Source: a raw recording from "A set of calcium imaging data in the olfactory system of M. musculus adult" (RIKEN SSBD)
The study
In vivo two-photon GCaMP imaging at several levels of the adult mouse olfactory system, comparing activity during nasal airflow (natural breathing, artificial sniffing or continuous flow) and during odors at several dilutions.

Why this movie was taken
It is one recording of many, not chosen for its content. A living, tracheotomized mouse expresses GCaMP3 (brighter when calcium rises) in olfactory bulb mitral/tufted cells; that these are dendrites in glomeruli is inferred. Odor: octylamine 1:100 (inferred from a file label) for 12 s; onset at about 55 s is inferred, not recorded. Artificial sniffing, one cycle per 0.6 s, is also inferred. Both panels show the same 481 x 24 µm strip, 0.66 µm per pixel. Top: gray fluorescence, lightly smoothed. Bottom: dF/F against the mean of 48-53 s, blurred by 4 µm: black no change, red +30%, yellow +80%, white +150% or more, blue -25%, cyan -50%. The 256 frames, each the mean of 3 scans, are 0.109 s apart and cover 48.0-75.9 s of an 81 s recording. Detector offset is not subtracted; motion and bleaching are uncorrected.

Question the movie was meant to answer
Does fluorescence in this strip change around the odor exposure or with the sniff cycle, and if so where, when and in which direction?

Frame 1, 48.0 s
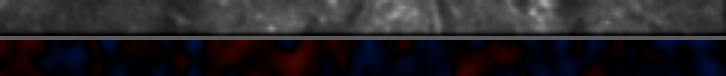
Mitral and tufted cells, the output neurons of the olfactory bulb, are at rest or only weakly active here, about 7 s before the inferred odor onset. Each normally sends its main dendrite into one glomerulus, where axons of sensory neurons sharing one odorant receptor release glutamate. Synaptic input and back-propagating spikes then raise dendritic calcium, which GCaMP3 reports with a lag of tenths of a second. Periglomerular and short-axon cells can inhibit these neurons, so odor may excite some glomeruli and suppress others.

The granular, brighter patches separated by dimmer tissue are probably dendritic tufts within glomeruli, though a 24 µm-high strip shows only slices of them. Resting brightness reflects indicator amount and focus as well as calcium, so brighter patches are not necessarily more active.

Tracheotomy uncouples breathing from nasal airflow, letting the experimenter impose sniffs. Because sensory neurons also respond to airflow pressure, each sniff could drive the bulb without odor; octylamine then tests what chemical input adds.

Weak increases and decreases lie side by side, with no glomerulus-sized region strongly active. One frame cannot separate sniff-locked activity from noise or slight tissue motion, and near-zero change is expected because the reference period includes this moment.

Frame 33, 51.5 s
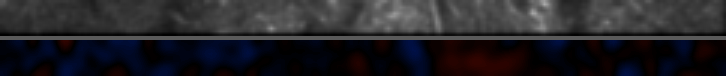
The mitral and tufted dendrites stay near baseline through these 3.5 s before odor, with no sustained calcium rise or fall. The bright puncta and the thin curved process hold position, so large tissue movement is not driving the signal.

Under that quiet baseline, three groups of dendrites already pulse weakly together. The tissue between the curved process and the bright cluster, the dimmer dendrites next to the cluster, and the outer side of the far territory peak near 48.5, 49.0, 49.8, 50.3, 50.8 and 51.5 s, about every 0.6 s. The slight rise near the process now is one of these peaks. Each pulse averages only about 1 to 2.5%, so single moments easily miss it.

That interval matches the inferred sniff. Airflow locks sensory neurons and bulb output neurons to the breathing rhythm even without odor, partly through mechanosensation (PMC7378796), so each artificial sniff is probably releasing a little glutamate in selected glomeruli. The brightest part of the middle does not pulse with them, which argues against a shared brightness fluctuation. Other territories show at most weaker modulation, close to the noise.

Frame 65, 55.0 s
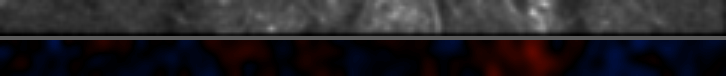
The mitral and tufted dendrites stay near rest for most of this interval, with only the weak sniff-rate pulsing continuing. The tissue between the curved process and the bright cluster is raised at 52.7 s, low at 53.8 s and raised again near 54.5 s, as the 0.6 s cycle predicts. The cluster's dim neighbours and the outer side of the far territory peak at nearly the same times, usually by a few percent.

The bright cluster departs slightly from this pattern just as octylamine is due, reaching about +7% on average and +10% locally at 54.9 to 55.0 s, with its dim neighbours near +4%. That exceeds its earlier flicker, but it is not yet an established response.

If it is real, stronger glutamate release from sensory axons could be raising dendritic calcium there. Odor delivery, the sensory neurons' cAMP cascade and GCaMP3 all add delay, so a response at exactly 55 s would imply an earlier onset than inferred. A stronger airflow-driven pulse, noise or a small focus shift remain possible. Persistence over the next second would favor odor. Weak decreases beyond the cluster are too small to call inhibition.

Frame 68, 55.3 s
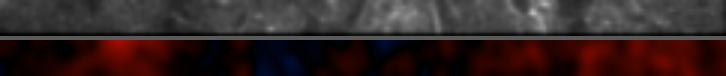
Mitral and tufted dendrites in two separate territories, about 300 µm apart, now appear to be starting a response. Beyond the bright cluster, calcium signal goes from slightly below baseline at 55.2 s to roughly +10% one frame later, over about 80 µm. The far territory at the opposite end, only faintly raised at 55.2 s, also reaches about +10 to +15%. The first rise stops sharply at the dim gap beside the cluster, as expected if the gap separates glomeruli.

The tissue between stays near baseline, which argues against a general brightness change. Probably the first odor-laden sniff has made sensory axons release glutamate synchronously into selected glomeruli, depolarizing their dendrites and letting calcium in. An airflow-driven burst remains possible, but it would have to be several times larger than the weak sniff-rate pulses seen before. A single frame cannot show persistence.

The cluster and its dim neighbours stay only slightly raised, at about +5%, so activation that might have begun there has not strengthened.

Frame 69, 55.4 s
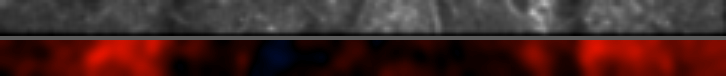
The mitral and tufted dendrites in both territories are still gaining calcium together, which makes this a real response rather than a one-frame fluctuation. Since 55.3 s each has climbed from about +10% to roughly +20%. The far territory has also filled out to about 50 µm, with an abrupt edge toward the quiet middle of the strip. The territory beyond the bright cluster still stops at the dim gap. These sharp edges fit separate glomeruli, each fed by its own receptor-defined sensory axons.

The near-simultaneous rise suggests a shared drive, probably one sniff delivering octylamine to both receptor populations, rather than activity spreading through the tissue between. Continued glutamate input and dendritic spiking could both add calcium, while GCaMP3's slow rise smooths their timing. Airflow alone is not excluded, but its pre-odor pulses reached only a few percent and no comparable paired rise appeared then.

The weak decrease in the middle has shrunk, giving no support for lateral inhibition yet.

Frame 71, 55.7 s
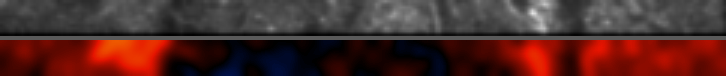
The mitral and tufted dendrites are now diverging in timing and strength, as expected if each territory receives its own sensory input. The bright cluster joins late: it rises from about +15% to near +30% in one frame and then gains only slightly, about one frame behind its neighbour across the still-quiet gap. Its receptor population may respond to octylamine more slowly or weakly, or its dendrites may need more input before they spike. Its raw fluorescence brightens without a clear change of position, so sideways motion is unlikely, though a small focus shift could exaggerate the change in so bright a structure.

The far territory climbs to about +40% in places by 55.5 s and then levels off, while the one beyond the gap stays near +20 to +25%. Calcium entry may already be approaching balance with removal.

Between them, a weak decrease has re-formed and widened, persisting for two frames. That reopens lateral inhibition, which had no support a moment ago, but at under about 5% it could still be noise.

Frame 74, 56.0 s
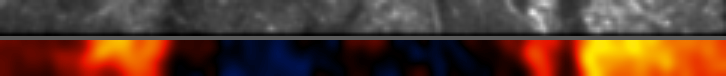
The mitral and tufted dendrites beyond the dim gap take a second, much larger calcium step. Their territory holds near +20% until 55.8 s, edges up at 55.9 s, then jumps to about +75% beside the gap and +45% at its outer end. Its raw fluorescence brightens with the puncta still in place, and the gap stays dark, so this is not a general brightness change.

The far territory climbs more modestly, to about +50 to +60%. This step follows the first by about 0.65 s, close to the 0.6 s spacing of the weak pre-odor pulses, so a second sniff probably brought stronger glutamate release, building on calcium and GCaMP3 signal left from the first. The earlier leveling-off was therefore more likely a pause between sniffs than calcium entry balancing removal.

The bright cluster stays near +30%, but it lagged last time. The weak decrease in the middle has persisted over about 60 µm, making noise less likely; inhibition, reduced ongoing input or a focus shift could explain it.

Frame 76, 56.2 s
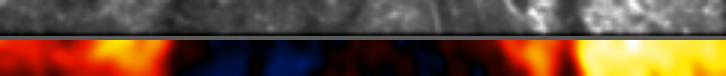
The mitral and tufted dendrites beyond the dim gap are still gaining calcium from the second step, but the rise is slowing. Most of it comes by 56.1 s, when the territory reaches about +100% or more and its outer end catches up at roughly +80%; by 56.2 s one spot nears +150%. Glutamate release from the sniff is probably waning while GCaMP3 is still catching up.

The bright cluster now takes its own second step, from about +30% to +50%, again roughly one frame after its neighbour. A repeated lag makes a slower or weaker input to this territory more likely than chance.

The far territory gains little, but the dendrites on its outer side climb from about +15% to +30%. They may belong to a late-recruited glomerulus, or receive blurred signal from active processes out of focus.

The middle stays weakly below baseline in two patches, so the decrease now outlasts single-frame noise, though its cause remains open.

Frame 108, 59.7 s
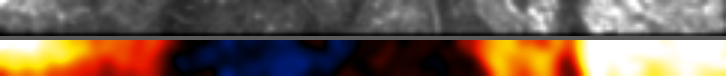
The mitral and tufted dendrites are now in a sustained odor response that beats with the sniffs. Beyond the gap, calcium signal reaches +150% over much of the territory by 56.8 s and clips in the ratio, but its raw fluorescence still pulses, peaking at about 56.8, 57.3, 58.0, 58.5 and 59.2 s. This 0.6 s spacing fits a burst of glutamate release with each sniff, on calcium that has not cleared from the last.

Dim dendrites beside the bright cluster are recruited over several sniffs, each pulse starting higher, from about +15% to roughly +70% by 58.7 s. They peak a little after the territory beyond the gap. With the cluster they form a sharp-edged area about 50 µm wide, perhaps one glomerulus whose input builds.

The far territory's outer side climbs past +100%, overtaking the first-active inner side, whose pulses vary: it falls, peaks again at 58.5 s and falls. Blur from the inner dendrites therefore cannot explain the outer rise; separate glomeruli are likelier.

The middle's weak decrease now spans about 95 µm and lasts throughout, making noise unlikely. In other mice, such suppression nearly always accompanied reduced glutamate input (PMC8059884), so less sensory drive is as plausible as interneuron inhibition; a small focus shift could contribute.

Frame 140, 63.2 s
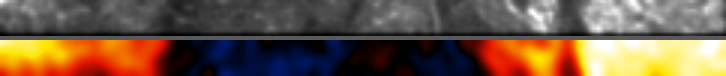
The mitral and tufted dendrites are losing part of their calcium signal sniff by sniff while octylamine is probably still present. Beyond the gap, calcium now swings every 0.6 s, from peaks near +140% to troughs that deepen from about +125% to +110%. Sensory-neuron adaptation or feedback inhibition of glutamate release could explain the decline. Bleaching may contribute, but the middle does not deepen in step, so it is unlikely to be the main cause.

The dim dendrites beside the bright cluster pulse at the same rate, about a tenth of a second later, and their peaks fall from about +70% to +45%. The cluster also pulses, between roughly +45 and +75%, without that decline. This weakens my one-glomerulus suggestion, though branches of different cells could diverge within one. The delays may reflect different input timing or different calcium handling.

The far territory's inner side pulses with strikingly uneven size: about +50% at 60.4 s, under +20% in the troughs at 61.1 and 62.3 s, then about +40% at 62.8 and 63.2 s. Steady adaptation does not fit; input varying from sniff to sniff, or intermittent inhibition, could.

The middle's weak decrease persists.

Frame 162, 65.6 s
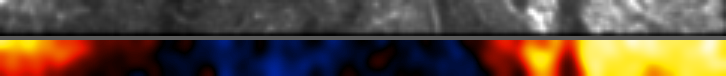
The mitral and tufted dendrites on the far territory's inner side almost stop responding while octylamine is probably still present. Their calcium signal falls from about +40% at 63.2 s to +20% at 64.0 s and below +10% by 64.4 s, gives one small pulse near +14% at 64.6 s, then sinks to about +3%. The raw fluorescence dims too. The other responding territories keep pulsing every 0.6 s, so the sniffs have not stopped. Probably their own sensory axons no longer drive these dendrites effectively, or local interneurons suppress them; the signal cannot separate these.

The outer side only slips from about +90% to +70%, leaving a sharp edge that strengthens the case for separate glomeruli.

Beyond the gap, calcium declines slowly, still swinging by about 20% with each sniff. The bright cluster keeps pulsing near +60 to +80%, while its dim neighbours drop to about +20 to +25%, further weakening my one-glomerulus idea. The tissue between these neighbours and the curved process slides from baseline to about -3 to -5%, and its own pulses nearly vanish, as reduced input or inhibition would predict.

The middle's weak decrease persists.

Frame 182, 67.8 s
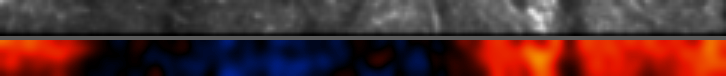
The mitral and tufted dendrites beyond the dim gap are losing their calcium signal quickly, most likely because octylamine has ended. They still pulse with each sniff, peaking near +110 to +115% at 65.8, 66.5 and 67.0 s; then the signal drops to about +60% by 67.5 s and +30% by 67.8 s with no further pulse. That matches the inferred offset near 67 s and suggests odor-driven sensory axons supported this territory until then. Once glutamate release falls, calcium clearance and GCaMP3 unbinding set the decay.

Offset is not uniform. The far territory's outer side falls to about +25 to +35%, and the bright cluster from about +80% at its last odor peak to +45%. The cluster's dim neighbours keep pulsing, from peaks near +24% to about +32% at 67.1 and 67.7 s. The tissue between them and the curved process rises from -5% to about +6% and begins to pulse again. Release from odor-evoked suppression could explain this, with airflow or lingering octylamine supplying the drive; the opposite directions rule out a general brightness change.

The far territory's inner side rebounded to about +25 to +35% at 66.3 s before returning to baseline, so its earlier silence was a long pause, not the end of its response.

The middle's weak decrease outlasts the presumed offset so far.

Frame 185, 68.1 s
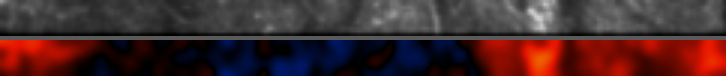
The mitral and tufted dendrites beyond the dim gap are now mainly clearing calcium, while others are only between pulses. Beyond the gap, the signal falls smoothly from about +30% to +15%. Since 67.3 s it has roughly halved every 0.35 s, a plausible pace for calcium removal plus GCaMP3 decay once glutamate release has largely stopped. No rebound appears about 1 s after the fall began, more than one inferred sniff. If sniffing continues, airflow alone is not enough to re-excite this territory, which favors octylamine as its main drive.

Clearance is uneven. This territory's outer end stays near +30%, so it probably retains some input or removes calcium more slowly. The bright cluster slips from about +45 to +35%.

The cluster's dim neighbours fall back from about +30% to +17%, and the far territory's outer side eases to about +20 to +30%. For the neighbours this repeats the trough seen at 67.5 s, one sniff earlier, so their fall is probably the gap between two bursts of input rather than the end of excitation. The middle's weak decrease persists.

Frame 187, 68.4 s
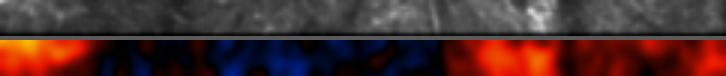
The mitral and tufted dendrites in two of the territories are being excited again, about a second after the presumed octylamine offset. The far territory's outer side climbs from roughly +30% to about +55% in its brighter parts, while its inner side stays at baseline. The bright cluster's dim neighbours rise from about +20% to +40%, and brighten in the raw fluorescence. The tissue between them and the curved process rises by about 10%, while the cluster barely changes. Beyond the dim gap, calcium keeps falling, so a general brightness change cannot explain this.

Such fast, paired rises suggest a shared sniff. For the neighbours this is the next beat of the 0.6 s rhythm they kept throughout the odor, following peaks at 67.1 and 67.7 s. A single rebound from inhibition would not repeat on that beat. Airflow alone or lingering octylamine could drive these territories, perhaps more effectively once odor-evoked suppression has eased.

The inner side and the territory beyond the gap, both without a new pulse, must have lost the input that these dendrites still receive. The middle's weak decrease persists.

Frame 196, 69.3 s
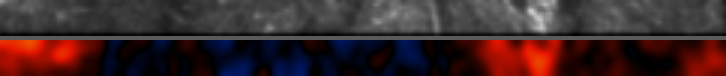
The mitral and tufted dendrites in two separate territories now pulse together, which supports sniff-driven input after octylamine should have ended. The cluster's dim neighbours fall from about +40% to +30% by 68.7 s, return to above +40% near 69.0 s, then drop to about +25%. The far territory's outer side dips and peaks nearly in step, reaching about +60% before falling to roughly +35%, while its inner side stays silent.

The neighbours' rises near 67.7, 68.4 and 69.0 s continue the 0.6 s rhythm of the odor period without a break. Each sniff probably makes sensory axons release a brief burst of glutamate, with calcium clearance and GCaMP3 decay shaping the fall. This favors sniff-timed drive over a single rebound from inhibition, but cannot separate airflow from lingering octylamine. The tissue between the neighbours and the curved process pulses on the same beat, between about +3 and +13%, more strongly than before the odor.

The bright cluster follows less regularly, rising to about +50 to +60% at 68.7 to 69.0 s and then falling to about +35 to +40%. Beyond the gap, calcium declines further without a clear pulse, arguing against focus shift as the shared cause. The middle's weak decrease persists, patchily.

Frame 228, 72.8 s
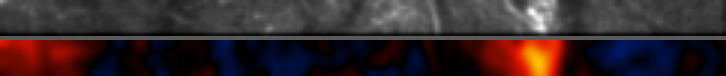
The mitral and tufted dendrites in the bright cluster are being driven harder again, four seconds or more after octylamine should have ended. Their signal stays near +35 to +50% until 70.5 s, climbs to about +70 to +75% at its core by 71.6 s, then holds near +70%, approaching but not exceeding its level during odor. Slow calcium clearance cannot explain a new rise. Renewed sensory input or release from inhibition is more likely. The cluster brightens without its puncta moving, though a small focus shift could add to this.

The sniff-rate pulsing continues elsewhere. The far territory's outer side, the cluster's dim neighbours and the tissue toward the curved process still peak about every 0.6 s, more than five seconds after the presumed offset. The far territory's peaks shrink slowly, from about +35% to +25% on average, and the neighbours swing between roughly +15 and +35%. So long a train makes airflow a likely drive, though octylamine lingering in the nose is not excluded.

Beyond the gap, calcium falls slightly below baseline from 71.6 s, by about 3 to 4%, with the outer end losing its residual signal too. Reduced spontaneous firing or inhibition could cause this undershoot, as could bleaching or focus shift.

The middle's decrease becomes shallower and patchier, which argues against bleaching as its main cause.

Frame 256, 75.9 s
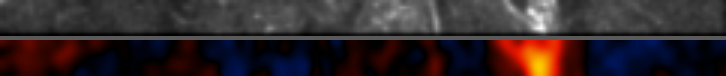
The mitral and tufted dendrites in the bright cluster remain strongly active while most of the strip returns toward rest. The cluster's core holds near +65 to +80% until 75.9 s, almost nine seconds after octylamine should have ended. With GCaMP3 beyond the gap having decayed within about a second, indicator lag cannot explain this. Lingering or airflow-driven input, reduced inhibition, or excitation sustained within the glomerulus could. The puncta stay put, but a lasting small focus shift cannot be excluded.

The cluster's dim neighbours and the tissue toward the curved process keep pulsing about every 0.6 s, with peaks weakening after 74.4 s. The rise of the neighbours at 73.8 s is one of these sniff-rate peaks rather than a slow wave. The far territory's outer side pulses on nearly the same beat as it fades, its peaks falling gradually from about +20 to +12%. The shared decline suggests a slowly failing drive to all three, such as the last octylamine leaving or the airflow response settling back toward its weak pre-odor size.

Beyond the gap, the slight undershoot persists without deepening, so progressive bleaching is a poor explanation. The middle remains weakly and patchily reduced.

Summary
Mitral and tufted dendrites receive glutamate from sensory axons sorted by odorant receptor, so neighbouring glomeruli can respond differently to one odor. Before 55 s these dendrites stayed near baseline, with only 1 to 2.5% pulses about every 0.6 s in three regions. At 55.3-55.4 s two territories about 300 µm apart gained calcium almost together, while the tissue between stayed quiet. The bright cluster followed by 55.7 s. A larger second step at 56.0-56.2 s, about one sniff later, took the territory beyond the dim gap to roughly +100%, and much of it went off-scale by 56.8 s.

Every strongly responding territory then pulsed about every 0.6 s. The far territory's inner side peaked first in the cycle; the cluster's dim neighbours and the far outer side peaked about 0.15 s after the territory beyond the gap. Slow courses diverged. The territory beyond the gap declined slowly and collapsed from 67.0 s, probably when octylamine ended. The far inner side fell nearly silent near 65 s and rebounded at 66.3 s. The neighbours peaked near 59 s, then weakened. The middle stayed below baseline from about 56 s. After offset the neighbours and the far outer side kept pulsing to the end, and the cluster climbed again from 70.5 s to near its odor level.

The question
The movie answers most of it. Fluorescence clearly changes around the odor: 48.0 s is near baseline, 55.4 s shows rises in both outer territories, and 59.7 s shows strong increases flanking a weakly decreased middle. By 68.1 s most of the rise is decaying, but 75.9 s shows the cluster still active. The timing makes odor the likely drive, and three more trials of the same strip repeat the pattern, although onset is inferred and there is no odor-free control.

Fluorescence also follows a regular 0.6 s cycle that matches the inferred sniff. It is weak before odor, strong during it, and persists afterwards only in some territories. The absence of pulsing beyond the gap after offset argues against a shared imaging artefact. Without an airflow trace, the match to sniffing rests on period alone, and phase relative to inhalation is unknown.

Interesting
1. The tissue toward the curved process and the cluster's dim neighbours pulsed weakly before odor and more strongly for at least seven seconds after it, while the territory beyond the gap pulsed clearly only during odor. Airflow probably drives the first group, with lingering octylamine an alternative. I am confident of the rhythm, less of the source. A recorded airflow trace with blank-odor trials and sniffs switched off would test it.

2. The bright cluster strengthened from 70.5 to 71.6 s, well after the presumed offset, while the territory beyond the gap dipped slightly below baseline. The other trials also show a late gain, differing in size and timing. Lingering input or release from inhibition could cause this. I am moderately sure it is neural, since the puncta did not move as it rose, but a focus shift remains possible. A calcium-insensitive red marker would test it.

3. The middle's weak decrease, about 5 to 7%, lasted through the odor and became shallower later, arguing against bleaching as its main cause; it recurs in the other trials. Reduced ongoing input is a strong candidate, since suppression in other mice nearly always accompanied lower glutamate (PMC8059884), but interneuron inhibition or a repeatable small focus shift is possible. Imaging glutamate release while locally blocking GABA receptors could separate them. The same experiment would show whether the far inner side's pause begins in its input.

